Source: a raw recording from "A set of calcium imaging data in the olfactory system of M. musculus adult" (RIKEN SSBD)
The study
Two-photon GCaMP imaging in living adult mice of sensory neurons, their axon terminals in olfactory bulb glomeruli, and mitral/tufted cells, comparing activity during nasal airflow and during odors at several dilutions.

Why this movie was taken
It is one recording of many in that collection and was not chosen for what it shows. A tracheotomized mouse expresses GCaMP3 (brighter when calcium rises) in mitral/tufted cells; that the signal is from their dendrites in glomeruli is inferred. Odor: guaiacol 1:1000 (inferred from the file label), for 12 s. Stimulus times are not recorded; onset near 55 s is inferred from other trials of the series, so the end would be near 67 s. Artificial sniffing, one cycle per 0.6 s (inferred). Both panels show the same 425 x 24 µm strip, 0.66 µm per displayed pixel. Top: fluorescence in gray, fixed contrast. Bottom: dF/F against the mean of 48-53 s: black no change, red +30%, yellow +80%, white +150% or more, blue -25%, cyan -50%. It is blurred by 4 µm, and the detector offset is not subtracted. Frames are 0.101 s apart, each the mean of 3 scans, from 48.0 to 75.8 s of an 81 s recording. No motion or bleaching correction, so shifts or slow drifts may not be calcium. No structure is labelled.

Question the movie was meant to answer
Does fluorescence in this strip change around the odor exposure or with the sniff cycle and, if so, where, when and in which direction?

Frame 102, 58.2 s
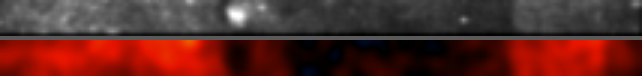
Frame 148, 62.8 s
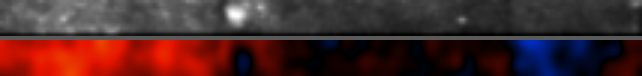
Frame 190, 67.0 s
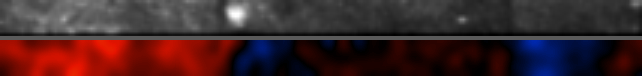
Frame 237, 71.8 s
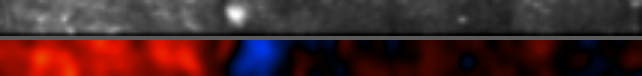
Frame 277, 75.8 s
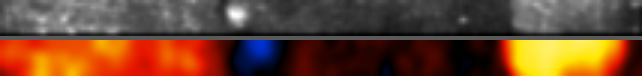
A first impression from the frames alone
The suppressed unit returns over a few sniffs, seconds after the inferred odor end, and overtakes the wide group. Seen: peaks are near 11% at 71.6 s, 35% at 72.8 s and 81% at 75.2 s. The patch is near baseline at 72.6 s and strongly elevated at 73.4 s. It ends above the wide group and far above its own pre-odor airflow pulses. Inference: a falling residual dose may bring a high-affinity unit back through its working range, so that the response is larger at a lower dose. This could be a within-trial reading of an inverted dose response. Waning inhibition or recovery from desensitization could also give a steep return.

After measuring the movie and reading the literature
Silenced smell unit revives seconds after odor ends
In four of four repeat recordings of one mouse brain field, a patch of smell-circuit output responds hugely to an odor, falls almost silent for about ten seconds while a neighbour keeps following each sniff, and regains large sniff-by-sniff pulses starting roughly two to four seconds after the odor should have stopped; why it does so is untested.

The dose explanation could not be tested: there is no concentration trace, blank, weaker dilution or varied odor duration. What follows separates what is seen from what is inferred. All counts are four trials of one field, probably one animal.

Seen. In 4 of 4 trials one compact patch of presumed mitral/tufted dendrites gives the largest onset response, then falls within about 3.5 s to a near-silent floor, while the wide group keeps following sniffs. The patch's modulation returns at 69.7-71.3 s. In this movie its phase-matched peaks climb 0.03, 0.12, 0.22, 0.37, 0.54, 0.67, 0.74, 0.83 from 71.0 to 75.2 s against 0.43 for the wide group. The first reader's figures are right, but the return takes eight or nine sniffs. The patch's peaks overtake in 4 of 4; on sniff-averaged signal the lead is clear in two trials and small in two.

Could processing have made it? Three-scan averaging cannot create the slow return or add a 0.6 s rhythm. Blur may leak a little signal into the silent patch. Motion, saturation, repeated frames and global brightness are excluded. The baseline window sets the depth of apparent suppression and the percentage comparison between units, and the white limit clips the onset response. The excerpt stops at 75.8 s, so the peak and end of the return are not seen.

Inferred. The wide group steps down about 12 s after onset in 4 of 4, consistent with odor end. Its sniff component remains 0.133-0.154 near the end against at most 0.011 before odor, so odor probably lingers. Release from high-dose silencing as odor falls is the leading account, at about even odds. It could act in receptor neurons (PMC6045664; PMC8059884) or through bulbar inhibition (PMC11908152).

Against this reading: the wide group also regrows in 4 of 4, suggesting shared recovery with time; the patch sinks slightly further as the wide group steps down; and a middle unit nearly loses its pulses in 4 of 4. Return pulses lead the earlier airflow pulses in phase, but the size runs from 21 to 133 degrees with the assumed cycle length, so this only weakly separates odor drive from airflow drive. OFF rebound, as in PMC13066794, and time-based recovery remain open.

Non-monotonic dose responses, high-dose adaptation and OFF activity are known. The nearest paper opened, PMC11908152, compares separate doses. What is left as new is the repeatable within-trial sequence. The source paper was not found and may plot it. Weaker dilutions, odor of varied duration with a concentration sensor, and receptor-axon imaging would decide.

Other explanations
(a) OFF rebound or rebound after suppression without need of residual odor (about 0.2). For: OFF excitation after suppression is reported in M/T glomeruli (PMC13066794). Against: pulses are sniff-locked and climb over more than 4 s; the unit was first strongly excited. (b) Recovery by time since exposure, regardless of dose (about 0.2). For: the wide group recovers too; return is 16.3-17.5 s from onset to the 0.1 level in all four trials. Against, weakly: the patch sinks slowly over 61-69 s instead of recovering; odor duration was never varied, so this cannot be separated. (c) Odor concentration rises again late, from the line or desorption (about 0.05). For: patch and wide group grow together. Against: the middle unit does not regain modulation. (d) Unresolved other (about 0.05), including unmasked airflow drive with raised excitability: the phase test is too dependent on the assumed cycle to exclude it. (e) Motion, focus, bleaching, display (below 0.01).

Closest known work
Nearest opened: PMC11908152 (passages). Same: M/T glomeruli whose response falls at high dose, linked to sensitivity and inhibition. Differs: separate doses; it says the drop is not rapid adaptation; the passages read describe no within-trial return. PMC13066794 (passages): persistent M/T OFF activity and rebound after suppression; same in delayed post-odor activity; differs in 5 s odors at fixed doses and no excitation-silence-return sequence in the passages read. PMC6045664 (passages): proposes sodium-channel inactivation limiting receptor-neuron firing at high odor levels; mechanism only. PMC4585128 (passages): peripheral habituation over minutes; cites Lecoq et al. 2009 on fast peripheral adaptation at high dose (that paper not opened). PMC8059884 (passages): glutamate and M/T calcium closely matched, including suppression. PMC9352350 (opened): no useful match. PMC3578271: abstract only, offset-coding juxtaglomerular cells. Left as new: the repeatable one-trial sequence of overshoot, near-silence and overtaking return next to a unit that follows every sniff.

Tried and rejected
Motion, saturation and repeated frames, global brightness change: rejected. My earlier '3-5 times' amplitude and '70-100 degrees' phase lead were too firm: corrected to 2.3-5.1 times (or 1.6-3.9 at the sniff frequency) and to a period-dependent 21-133 degrees after the robustness test. Complete silence: narrowed to near-silence. Deeper blue in trials 6-8 than in main reflects mostly the higher pre-odor baseline (0.154-0.165 against 0.138; floor 0.115-0.121 in all). Searches for a direct precedent found none.

